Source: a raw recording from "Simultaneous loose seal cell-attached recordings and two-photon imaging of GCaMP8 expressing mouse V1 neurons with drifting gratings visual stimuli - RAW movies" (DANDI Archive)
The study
The authors express jGCaMP8 or comparison calcium sensors in mouse primary visual cortex by AAV injection (synapsin promoter). They image layer 2/3 while a loose-seal pipette records one neuron's action potentials, to test how quickly and reliably fluorescence reports spikes.

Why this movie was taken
It is one of many recordings pairing imaging with spikes, not chosen for its content. Cell bodies and neuropil express jGCaMP8f (brighter when calcium rises), about 105 µm deep in a lightly anaesthetized mouse. The pipette-recorded cell, a putative interneuron, is about 49% from the left and 49% from the top of each panel; its spikes are not drawn. Top: fluorescence, fixed contrast. Bottom: dF/F against each pixel's 25th percentile in the clip, -9.4% (black) to +182.2% (white), dim pixels damped. Pixels 0.42 µm. Acquired at 122 Hz, 20 raw frames averaged per frame (about 0.16 s), so faster changes are blurred; 201 frames, 0 to 32.8 s, an excerpt of a longer recording. Smoothed; no motion or bleaching correction. Full-field gratings (1 Hz) drift at 1.8-3.8 s (45 deg), 5.8-7.8 (270), 9.8-11.8 (135), 13.8-15.8 (180), 17.8-19.8 (90), 21.8-23.8 (360), 25.8-27.8 (180) and 29.8-31.8 (225).

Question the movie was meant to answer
Does fluorescence change in the recorded cell, other cells or the neuropil, when, and with what relation to the gratings?

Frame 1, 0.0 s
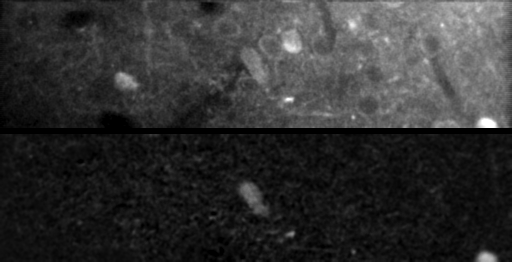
The tissue is layer 2/3 of mouse visual cortex, where local pyramidal cells and inhibitory interneurons sit in a felt of axons and dendrites. Each spike opens voltage-gated calcium channels; the calcium binds jGCaMP8f, which brightens within milliseconds and dims quickly, although a soma that clears calcium slowly can stay bright for longer than the sensor alone would. Many somata appear as faint rings around dark nuclei, as expected for a sensor kept out of the nucleus, while a few are filled and bright, from high expression, high calcium or nuclear entry. Dark bands and patches are probably blood vessels, which carry no sensor. The gratings will test whether the recorded neuron, its neighbours and the neuropil are driven by visual motion, and in which directions.

No grating is on yet, but the network is not silent. The elongated recorded cell stands almost 60% above its own low-activity baseline over its whole soma and tapering end, and a soma at the lower right edge and a small spot, probably a neurite, below the recorded cell are also raised. The other somata and neuropil are near baseline. The pipette's first spike in the excerpt comes only at 0.1 s, so most of the recorded cell's calcium was probably left by a bout of firing already under way.

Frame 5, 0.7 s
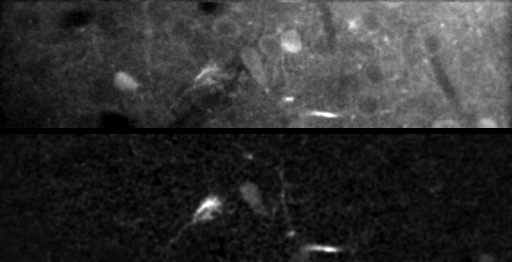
Without any grating, separate neuronal processes have just become active together. A branching tuft beside the recorded cell, with a tapering trunk, is faintly raised by 0.5 s and flares at 0.7 s, when a straight process below the recorded cell and a thin beaded one beside it also light up. Their shapes suggest dendrites, perhaps with an axon for the beaded one, and calcium entry during spikes or a dendritic event is the likely cause. They may belong to one neuron or to several sharing a burst of spontaneous input; no connection is visible. Most somata and the diffuse neuropil stay near baseline, arguing against a broad network event.

The soma at the lower right edge loses most of its signal within about 0.3 s, as expected when firing stops and calcium is cleared. The recorded cell falls by about a third, from almost 60% to 40% above baseline, although the pipette catches five spikes between 0.1 and 0.4 s. Those spikes were therefore too few to hold the level, and calcium from a stronger bout before the excerpt is probably draining away beneath them.

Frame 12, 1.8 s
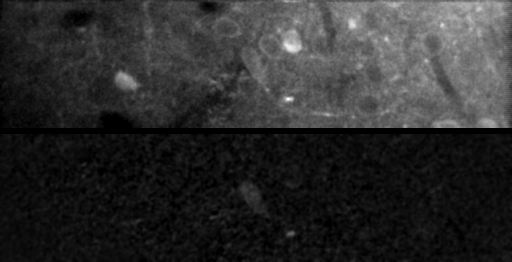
The burst in the processes ends and they clear their calcium, each at its own pace. The thin beaded process is almost back to baseline by 0.8 s. The straight process fades to a trace by 1.0 s, when the tuft's main branch still glows after its finer branches have dimmed, and by 1.3 s the tuft is dark too. Thin neurites often clear calcium faster because they have more membrane per volume, but the tuft may also have had a larger or longer burst. No signal visibly travels from one process to another, so whether they belong to the same neuron remains open.

The recorded cell dims far more gradually and is still modestly raised at 1.8 s. That outlasts the sensor's own decay, so continued low-rate firing is likely, though slow calcium clearance in an interneuron could contribute. The small spot below it also stays raised. Other somata and the neuropil remain quiet as the first grating begins, leaving a low background against which to judge a response.

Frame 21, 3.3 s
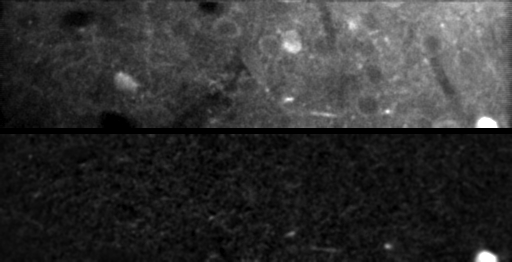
One neuron now fires strongly while the recorded cell falls quiet, and the neuropil does not take part, so the first grating coincides with selective activity. The soma at the lower right edge flickers to almost 50% above baseline at 2.5 s, sinks to about 20%, and then climbs over 3.0 to 3.3 s to about 160%. Two surges 0.8 s apart could follow the 1 Hz cycle of the grating, the second carrying many more spikes, but this cell was also active before any stimulus, so one trial cannot establish a visual response.

At 3.3 s a small spot, probably a neurite or bouton, also brightens as the soma peaks, and the straight process below the recorded cell rises weakly; their parent cells are unknown.

The recorded cell holds a steady 25 to 30% for the first 0.7 s of motion and then sinks to about 12% by 3.3 s. The pipette shows why: it keeps firing until 2.8 s, a second into the grating, and then stops, and the calcium drains afterwards. Delayed visual suppression or a bout ending by chance would both fit. The small spot below it stays raised, so the two need not share a source.

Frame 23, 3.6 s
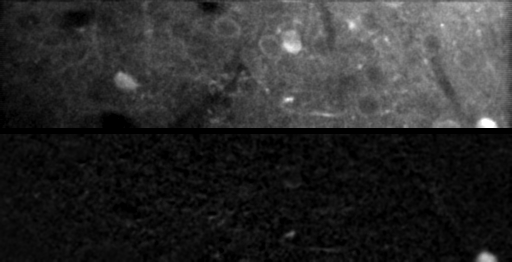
The corner neuron's burst winds down before the grating ends at 3.8 s. Its soma stays very bright at 3.4 s, then loses part of its signal by 3.6 s, although it remains well above baseline. Firing has probably slowed or stopped while the sensor and the cell clear the remaining calcium. Because the brightest values are clipped, the decline could have begun slightly earlier. A burst that wanes during continuing motion would fit a preferred phase of the 1 Hz grating or adaptation, but spontaneous bursting fits just as well.

The small spot that flashed at 3.3 s has almost gone by 3.4 s, suggesting a brief event in a thin neurite or bouton, perhaps one or a few spikes, with fast calcium clearance. The small spot and thin process below the recorded cell remain weakly raised.

The recorded cell stays near baseline and the neuropil quiet, so neither shows a clear response to this direction so far.

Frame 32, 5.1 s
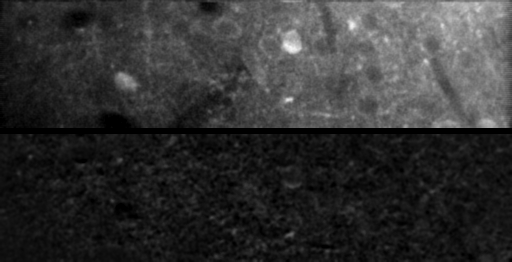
The corner neuron stops firing strongly around the end of the grating, while the recorded neuron begins to fire again in the gap that follows. The corner soma has a small second rise at 3.9 s, falls by almost half at 4.1 s, then fades through a tail to near baseline by about 4.9 s. Some spiking therefore continued to the end of motion at 3.8 s, and the sharp drop just afterwards fits loss of visual drive, although a spontaneous burst ending by chance remains possible after one trial. The tail probably reflects residual calcium clearance, perhaps with a few late spikes.

The recorded cell blips to about 13% at 3.8 s, just after a pair of spikes at 3.7 s, and falls back to almost nothing by 4.4 s; a single spike at 4.1 s leaves no visible mark. Its soma is then faintly raised, at 13 to 17%, from 4.8 s. The pipette places the first spikes of this new bout at 4.6 s, with no grating on. The straight process fades to baseline, the small spot below the recorded cell remains raised, and the neuropil stays close to rest.

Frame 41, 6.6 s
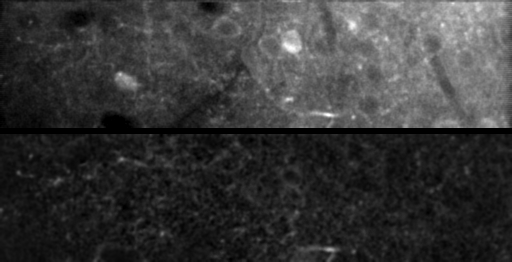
The cortex now answers the second grating broadly: from about 6.2 s, roughly 0.4 s into motion, the diffuse neuropil climbs on both sides of the recorded cell and is about 10% above baseline by 6.6 s. Thin beaded neurites brighten with it, while the bright filled soma nearby and the vessels barely change, so calcium in many visually driven axons and dendrites explains this better than a focus shift. Neuropil in layer 2/3 is known to respond more reliably to gratings than single somata do (PMC5519560).

Before the grating, the tuft and the straight process flare together at 5.4 s, repeating their joint event at 0.7 s and again without a stimulus. The tuft is dim by 5.6 s. The straight process then flares without it at 6.2 to 6.4 s, with a side branch, and stays raised at 6.6 s, so motion probably drives it too.

The recorded neuron's bout continues. Its soma reaches about 27% by 5.7 s and sags only to 18 to 20% by 6.6 s, while the pipette shows firing from 4.6 s through this interval. The onset preceded the grating, so motion did not start it. The corner neuron stays quiet.

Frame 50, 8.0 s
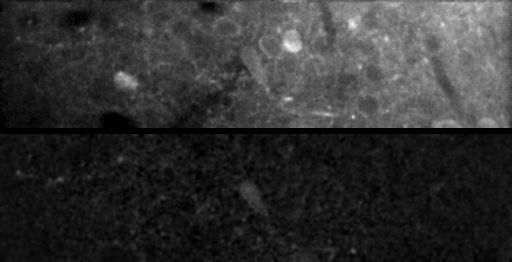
The neuropil response peaks and ends with the second grating, and the recorded neuron fires harder during it. Diffuse fluorescence reaches about 15% above baseline near 6.9 s, remains above 10% until motion stops at 7.8 s, and is at about 6% by 8.0 s. Its spread across the field and its fall within a fraction of a second of the end of motion point to visually driven calcium in many axons and dendrites, and the thin beaded neurites fade with it.

The recorded soma and tapering end rise from 6.9 s to almost 60% by 7.2 s, much more than the neuropil around them, and a process at the soma's other end also lights up. The pipette records 36 spikes in the bout that began at 4.6 s, ending at 7.5 s; the soma then dims to about 30% by 8.0 s as calcium clears. Motion did not start this bout but may have strengthened it.

At 7.5 s the tuft flares together with the straight process, as it has done without a grating, so they probably share input or a parent neuron. The straight process peaks at 6.4 and 7.5 s, about one grating cycle apart, which suggests drive by stimulus phase. The corner neuron shows no clear response.

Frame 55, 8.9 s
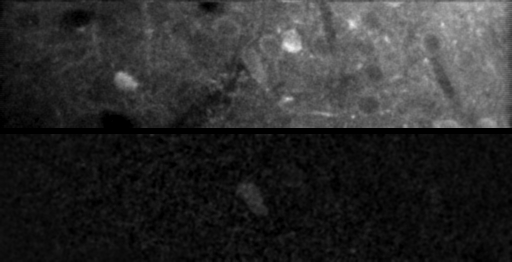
The recorded neuron stays active after the second grating, so its calcium is not simply following the motion. Its soma and tapering end rise slightly to almost 40% at 8.2 to 8.4 s, then ease to about 25% by 8.9 s. The pipette accounts for this: six spikes between 8.0 and 8.3 s lift the signal, a half-second pause lets it sink, and firing has just resumed at 8.8 s. Visual drive could have strengthened a bout that outlasts it, but spontaneous input explains these spikes equally well, since no grating is on.

The neuropil returns to rest, falling from about 6% to 1 or 2% above baseline. A thin beaded neurite far from the recorded cell, on the dimly labelled side, dims with it and is almost gone by about 8.7 s, as the other thin neurites fade. Their joint fall after motion ends is best read as visually driven axons and dendrites falling silent, and the recorded cell's signal outlives it, so that signal is not borrowed from the surrounding neuropil. The tuft and the corner neuron stay quiet, with no clear offset response.

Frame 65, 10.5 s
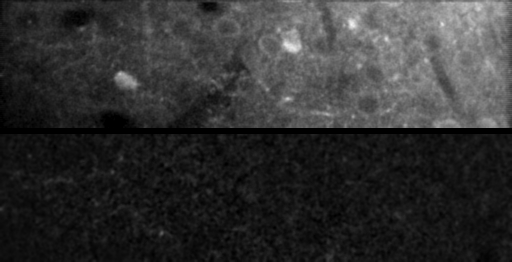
The recorded neuron stops firing almost as soon as the third grating appears, while the neuropil begins to respond. The pipette records nine spikes from 8.8 to 9.9 s, so the cell fires through the gap and for about 0.1 s of motion (from 9.8 s), then falls silent. Its soma, about 30% above baseline near 9.0 s, is already easing to 18% at 9.8 s, so firing was thinning beforehand; it then drains to 10% by 10.5 s without new spikes. The slow tail therefore reflects this cell's calcium clearance, over roughly a second, rather than a gradual end to firing. Suppression by the grating is plausible, but one trial cannot separate it from a bout ending by chance.

Diffuse neuropil lifts by about 6% by 10.5 s. At 10.2 s a short branch at the straight process brightens and stays about 25% above baseline, while the straight process itself barely changes. Faint neurites and a bright dot on the dimly labelled side appear too. A branch there also brightened about 0.4 s into the second grating, so visually driven calcium is the likelier reading. The corner neuron stays quiet.

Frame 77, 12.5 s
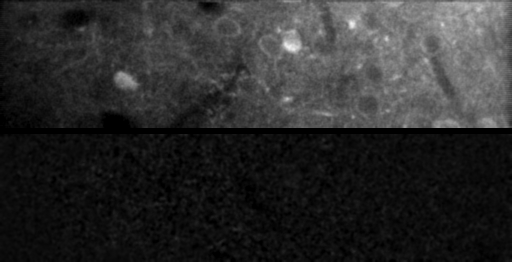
The neuropil responds throughout the third grating while the somata in view stay quiet. Diffuse fluorescence holds about 5 to 7% above baseline until motion stops at 11.8 s and is back at rest by 12.5 s. The short branch at the straight process remains raised, fluctuating between about 10 and 35%, and is nearly dark by 12.1 to 12.5 s. On the dimly labelled side, faint neurites and the bright dot likewise persist to 11.8 s and then disappear. Because these structures brighten and fade together with motion while the filled soma beside the recorded cell keeps its brightness, visually driven calcium in axons and dendrites is likelier than a focus shift. The inputs are therefore active even though few local cell bodies fire visibly.

The recorded neuron sinks to the bottom of its range and becomes slightly darker than its surroundings. The pipette confirms that it is silent, so what fades here is calcium left from spikes that ended at 9.9 s. The silence spans the whole grating but outlasts it, so inhibition driven by motion cannot be its only cause. The corner neuron, tuft and straight process show no clear event.

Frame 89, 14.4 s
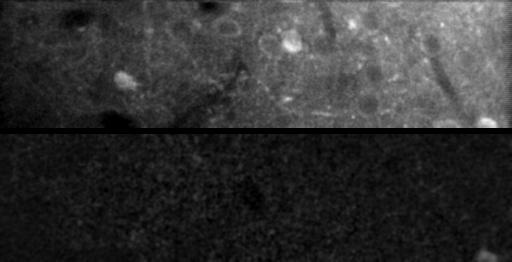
The corner neuron resumes firing just after the fourth grating begins, and the neuropil rises with it. The corner soma is at baseline at 13.8 s, flickers to about 30% by 14.1 s and reaches 45% at 14.4 s. The rise fits repeated spiking, weaker than the burst during the first grating. Two bouts during gratings, and none seen in the gap between, strengthen the case for visual drive, but the activity before any stimulus keeps chance open. Strict tuning to the first direction now looks less likely. The shorter delay could reflect a different grating phase; this direction repeats at 25.8 s, allowing a test.

Diffuse neuropil is about 6% above baseline by 14.4 s, starting within roughly 0.3 s of motion, so input to the area is again visually driven. A short process on the dimly labelled side also brightens from 14.3 s.

The recorded cell stays at its lowest level, and it stands out as a dark patch at 14.1 to 14.4 s chiefly because the neuropil around it has brightened. The pipette confirms that it fires no spikes here; inhibition is possible, but the silence began long before this grating.

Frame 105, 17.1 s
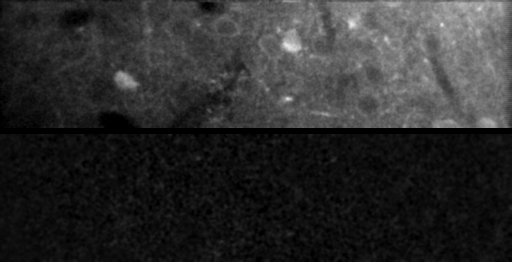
The corner neuron fires through the fourth grating and falls silent after it, and the neuropil follows the same course. The corner soma fluctuates between about 30 and 50%, with peaks at 15.1 and 15.7 s, then drops to about 13% by 16.2 s, just after motion ends at 15.8 s, and to below 10% by 16.6 s. Renewed spiking must sustain it, but its peaks come too irregularly to show the 1 Hz rhythm of the grating. A second bout ending with motion strengthens the case for visual drive. Diffuse neuropil stays about 5 to 7% above baseline during motion and settles to 1 or 2% after it. The short process on the dimly labelled side is active with the grating too, then fades.

The recorded cell remains dark through the motion, then fires again: the pipette catches three spikes from 16.7 s, and its soma lifts very slightly while the neuropil sinks, which is why its dark patch disappears by 17.1 s.

At 16.6 s a thin, curving process near the corner neuron flares without a grating and is gone by 16.7 s. That soma is falling quiet, so another neuron's axon or dendrite, spontaneously active, is likelier.

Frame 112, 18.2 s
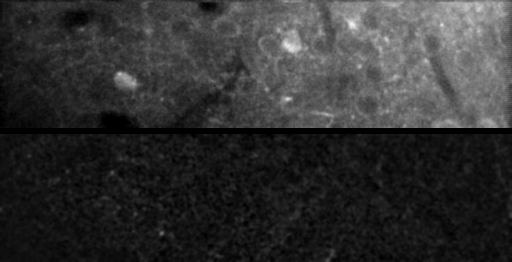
The neuropil answers the fifth grating within about 0.4 s, and the recorded neuron's brief return to firing is cut short. Diffuse fluorescence rises on both sides to 5 or 6% above baseline by 18.2 s. The short branch at the straight process is raised to almost 30%, as at 6.2 and 10.2 s, again about 0.4 s after motion onset, and the bright dot and faint neurites on the dimly labelled side return. A third match at that delay makes visually driven calcium entry the best explanation; the filled soma beside the recorded cell barely changes, which argues against a mere focus shift.

The pipette shows three spikes at 16.7 to 17.2 s and five more at 17.6 to 18.0 s, after which the cell pauses, about 0.2 s into motion. The soma rises by only about 10%, to just above baseline, at 17.7 to 18.2 s, so fluorescence barely reports so few spikes. As with the third grating, firing stops just after onset, which hints at visual suppression.

Before motion, the tuft flares weakly at 17.2 s without the straight process and is gone by 17.5 to 17.7 s, probably a spontaneous event. The corner neuron has not resumed firing.

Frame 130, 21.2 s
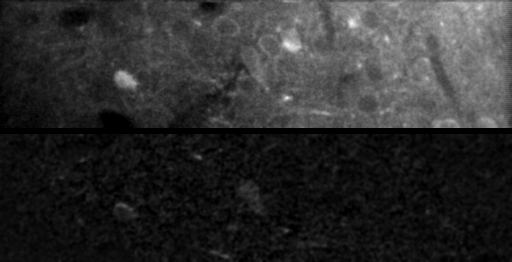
The straight process and its side branch show two calcium rises during the fifth grating, about one cycle apart, on top of a sustained neuropil response. The process is bright with its branch at 18.7 s, dims by 19.2 s, is bright again at 19.7 s, and largely fades by 20.2 s, just after motion ends. The second grating, moving in the opposite direction, also gave peaks about a second apart, so drive by the phase of one orientation is plausible, though flares without gratings leave chance open. Diffuse neuropil stays 6 to 10% above baseline during motion and is near rest by 20.3 s.

The recorded neuron pauses from 18.0 s and, according to the pipette, starts firing again at 19.1 s, 1.3 s into motion. Its soma signal lags, clearing the neuropil only from about 20.2 s and reaching some 25% by 21.2 s. The new bout is therefore not a rebound after the grating; spiking probably began sparsely or calcium built up slowly.

A short process on the dimly labelled side also flares after motion, from 20.5 s. Edge signals at the distant filled soma reflect a slow sideways drift of about a quarter of a micrometre. The corner neuron shows no response to this direction.

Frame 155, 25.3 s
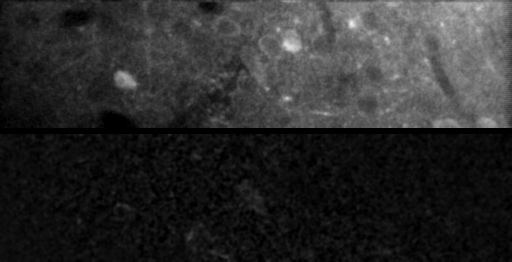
The recorded neuron stops firing just as the sixth grating begins to drift and resumes before it ends. Its soma and tapering end hold about 25 to 30% until 22.0 s, then fall to about 11% by 22.5 s and almost to baseline by 23.1 s. The pipette shows that the bout ended at 21.9 s, 0.1 s after onset, and restarted at 23.3 s, 1.5 s into motion; the soma follows with a modest rise to about 16% at 24.1 s and 14% at 25.3 s. Pauses just after onset also followed the third and fifth gratings, which strengthens the case for visual suppression, perhaps through other interneurons. Continued firing into the first two gratings shows that it is not uniform.

The corner neuron peaks near 46% at 22.3 s, flickers between about 10 and 30%, rises again at 23.9 s and is near baseline by 24.6 s. A third bout matched to a grating makes visual drive likelier.

Unlike most earlier gratings, this one barely moves the diffuse neuropil. The straight process's short branch still responds, at about 25 to 33% from 22.5 to 23.0 s. At 25.3 s a faint patch beside the vessel rises, from neurites or slight movement.

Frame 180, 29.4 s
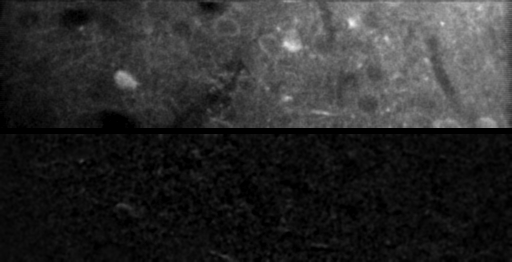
The corner neuron responds again to the repeated 180-degree grating, passing the test set at 14.4 s. Its soma flickers to about 18% at 26.1 s, 0.3 s after onset and so with the same delay as the first time, returns to baseline at 26.6 s, then peaks above 50% at 27.1 and 27.7 s. It is still raised at 28.0 s, just after motion stops, and almost gone by 28.7 s. Modest repeated spiking is likely, and visual drive is now the better explanation; the late tail may be calcium clearance, perhaps with a few spikes after motion.

The recorded neuron's bout, 22 spikes since 23.3 s, ends at 25.8 s, exactly as motion begins. Its soma, just under 20% until then, drains to 4% by 26.6 s and stays low. Two spikes at 27.5 to 27.7 s leave no visible mark. This is the fourth grating to be followed at once by a pause, so visually recruited inhibition is increasingly likely, though bouts ending by chance remain possible.

Diffuse neuropil rises only by 2 or 3%, less than at the first 180-degree grating, with faint neurite texture at 26.6 to 27.2 s. Visual input was probably weaker this time. The network is quiet again by 29.4 s.

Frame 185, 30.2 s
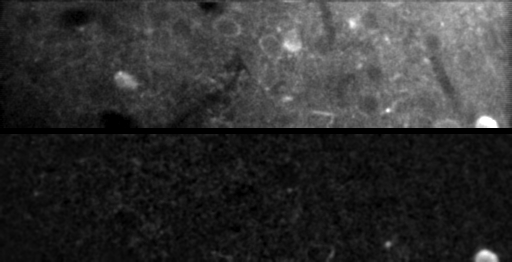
The corner neuron fires strongly almost as soon as the eighth grating (225 degrees) begins. Its soma is at baseline at 29.8 s, about 40% at 30.0 s and near 130% at 30.2 s, while the soma beside it barely changes, so repeated spiking explains this better than focus. Strong responses at 45 and 225, weaker ones at 180 and 360, and none clear at 90, 270 or 135 now fit orientation tuning with 45/225 as the likely preferred axis, although most directions were shown once. The delay is far shorter than in the first grating, perhaps because of a different starting phase.

A small spot, probably a bouton or neurite, brightens with the soma, as one did at 3.3 s; it could belong to this neuron or share its input. The straight process's short branch lights up at 30.2 s, again about 0.4 s after onset, and the diffuse neuropil has begun to climb, to about 5%, so visual input is reaching the whole field.

The recorded neuron stays near baseline in fluorescence. The pipette shows two spikes at 29.7 s and none after motion begins, which would fit suppression, but so few spikes are weak evidence.

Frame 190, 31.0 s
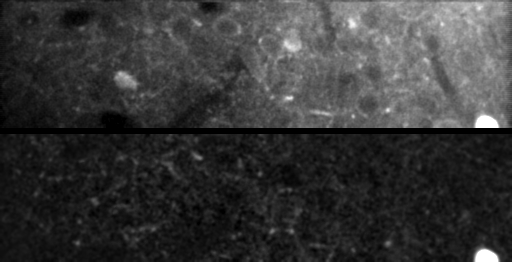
The corner neuron now fires harder and keeps firing through most of a cycle of the 225-degree grating, supporting this as part of its preferred axis, while the neuropil responds across the whole field. The corner soma climbs further by 30.3 s and stays at the display ceiling through 31.0 s. Such a plateau far outlasts the sensor's decay, so repeated spiking must be continuing. Clipping hides any 1 Hz modulation.

The small spot that rose with it stays bright at 30.3 s, halves at 30.5 to 30.7 s and recovers most of its signal by 31.0 s. It could belong to this neuron, with local calcium following a rhythm that the clipped soma hides, or to another driven cell.

Diffuse neuropil rises steadily to about 11% by 31.0 s, and thin neurites spread on the dimly labelled side with it, as in earlier gratings, so driven axons and dendrites are the likely source. A short process there brightens abruptly at 31.0 s. The straight process is only weakly raised.

The recorded cell begins to fire again: the pipette shows spikes from 30.6 s, 0.8 s into motion, and its soma lifts to about 17% by 31.0 s. The small spot below it brightens from 30.5 s as well.

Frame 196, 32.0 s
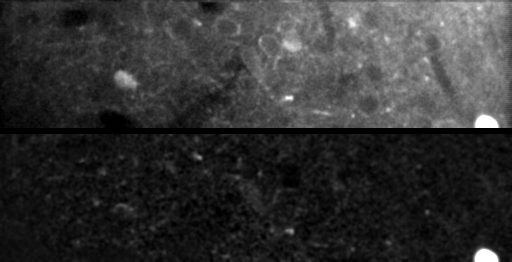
The recorded neuron is active during the eighth grating, while the neuropil reaches its peak and then falls back as motion ends. The recorded soma and tapering end rise from 31.0 s to about 30% at 31.3 to 31.5 s and are still near 22% at 32.0 s, just after motion stops at 31.8 s. Its signal exceeds that of the surrounding neuropil and outlasts its fall, and the pipette confirms a bout that began at 30.6 s, so this is real firing. The onset, 0.8 s into motion, means that at most the start of this grating suppressed the cell, and the grating may even have driven it later.

Diffuse neuropil peaks near 12 to 14% around 31.3 s and drops to about 6% by 32.0 s, the expected course for visually driven axons and dendrites. The short process on the dimly labelled side keeps rising until 31.7 s, long after it brightened at 31.0 s, and dims once motion stops, so driven calcium entry is likely there.

The corner neuron remains at the display ceiling through 32.0 s, so strong firing probably lasted most of the motion; the clipping hides any early decline. The small spot below the recorded cell stays bright.

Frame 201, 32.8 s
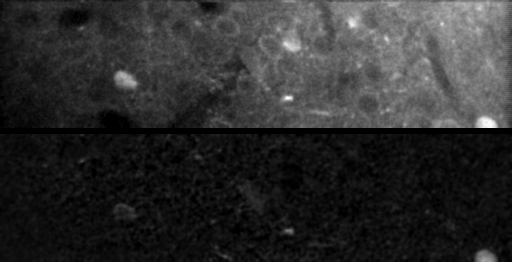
The corner neuron's strongest response outlasts the eighth grating, then begins to decay, while the neuropil returns to rest. The corner soma stays at or near the display ceiling until 32.1 to 32.3 s, almost half a second after motion stops, then loses about a quarter of its signal per sampled interval, reaching about 75% at 32.8 s. After the first grating it had lost most of its signal within about 0.3 s. Some spikes after motion are therefore likely, although clipping and a larger calcium load could also delay the visible fall. The association with gratings still favours visual drive.

The recorded neuron continues its weak bout after motion, holding about 20 to 25% across its soma and tapering end until 32.5 s and dimming to 16% by 32.8 s. The pipette's last spike falls at 32.5 s, so the final dimming is calcium clearing. Its firing thus outlasts the motion, as it did after the second grating.

Diffuse neuropil falls from about 6% to 1 or 2% within a second of motion ending, and the thin neurites fade with it. The small spot below the recorded cell does not: it stays about 40% above baseline, so it follows a slower or independent source of calcium.

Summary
In layer 2/3, spikes open calcium channels and the entering calcium brightens jGCaMP8f, so each soma's signal loosely follows its recent firing. Diffuse neuropil and many thin neurites brighten during most gratings and settle soon after, so visual input reaches the whole field, while only a few cell bodies respond visibly. The recorded neuron, a putative interneuron, fires in bouts lasting up to about three seconds, and its soma takes roughly a second to clear calcium after the last spike. Its signal is highest at 0 and 7.2 s, with weaker rises at 4.8-6.6, 20.2-22.5, 23.5-26.4 and 31.0-32.8 s, and it is silent from 9.9 to 16.7 s. The corner neuron is also active at 0 s, but its later activity accompanies gratings: strong at 2.5-4.3 and 30.0-32.8 s, weaker at 14.1-16.2, 22.3-24.3 and 26.1-28.5 s. A tuft and a straight process flare together at 0.7, 5.4 and 7.5 s.

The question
The movie answers mostly. Neuropil rises at about 0.3-0.5 s and peaks about 7-15% above its pre-grating level for 270, 135, 180, 90 and 225 degrees, 2-4% for the second 180, and not clearly for 45 or 360 (6.9, 11.2, 14.8, 19.7, 31.3 s). The bright filled soma beside the recorded cell barely changes, arguing against focus or laser power. The corner neuron is probably visually driven: strongly at 45 and 225, weakly at 180 (both times) and 360, and not clearly at 270, 135 or 90. The recorded cell is not simply driven: its spikes stop within about 0.2 s of onset for 135, 90, 360 and the second 180 degrees, and pause for 225, returning 0.8-1.7 s after onset where they return during motion. It fired on into 45 and throughout most of 270. Suppression is likely, but unproven from one excerpt.

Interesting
1. The recorded neuron pauses just after five of the seven gratings that found it firing, though it fires through much of two others. Shifting its spike record against the gratings gives so many pauses only about 1% of the time. Some interneurons, notably VIP cells, are suppressed by most gratings (PMC7591255); this cell's type is unknown, and a coincidence of slow bouts remains possible. Confidence is moderate. Align its spikes to many repeats of each direction, and identify the cell type.

2. The tuft and straight process flare together at 0.7, 5.4 and 7.5 s, yet the straight process also brightens without the tuft, peaking about 1 s apart during 270 (6.4, 7.5 s) and 90 degrees (18.7, 19.7 s). This could be shared input to two neurons, or one neuron whose branches are sometimes active separately. Joint flaring is clear; a common origin and phase drive are guesses. Sparse labelling and fast volumetric imaging would trace the parent cells.

3. Neuropil responds to directions that move few visible somata. It may sum long-range and local axons and dendrites; visual neuropil is known to be more reliable than somata (PMC5519560). Confidence in the response is high, in its source low. Image sensor restricted to thalamic or local axons, with a calcium-insensitive red marker to exclude movement.

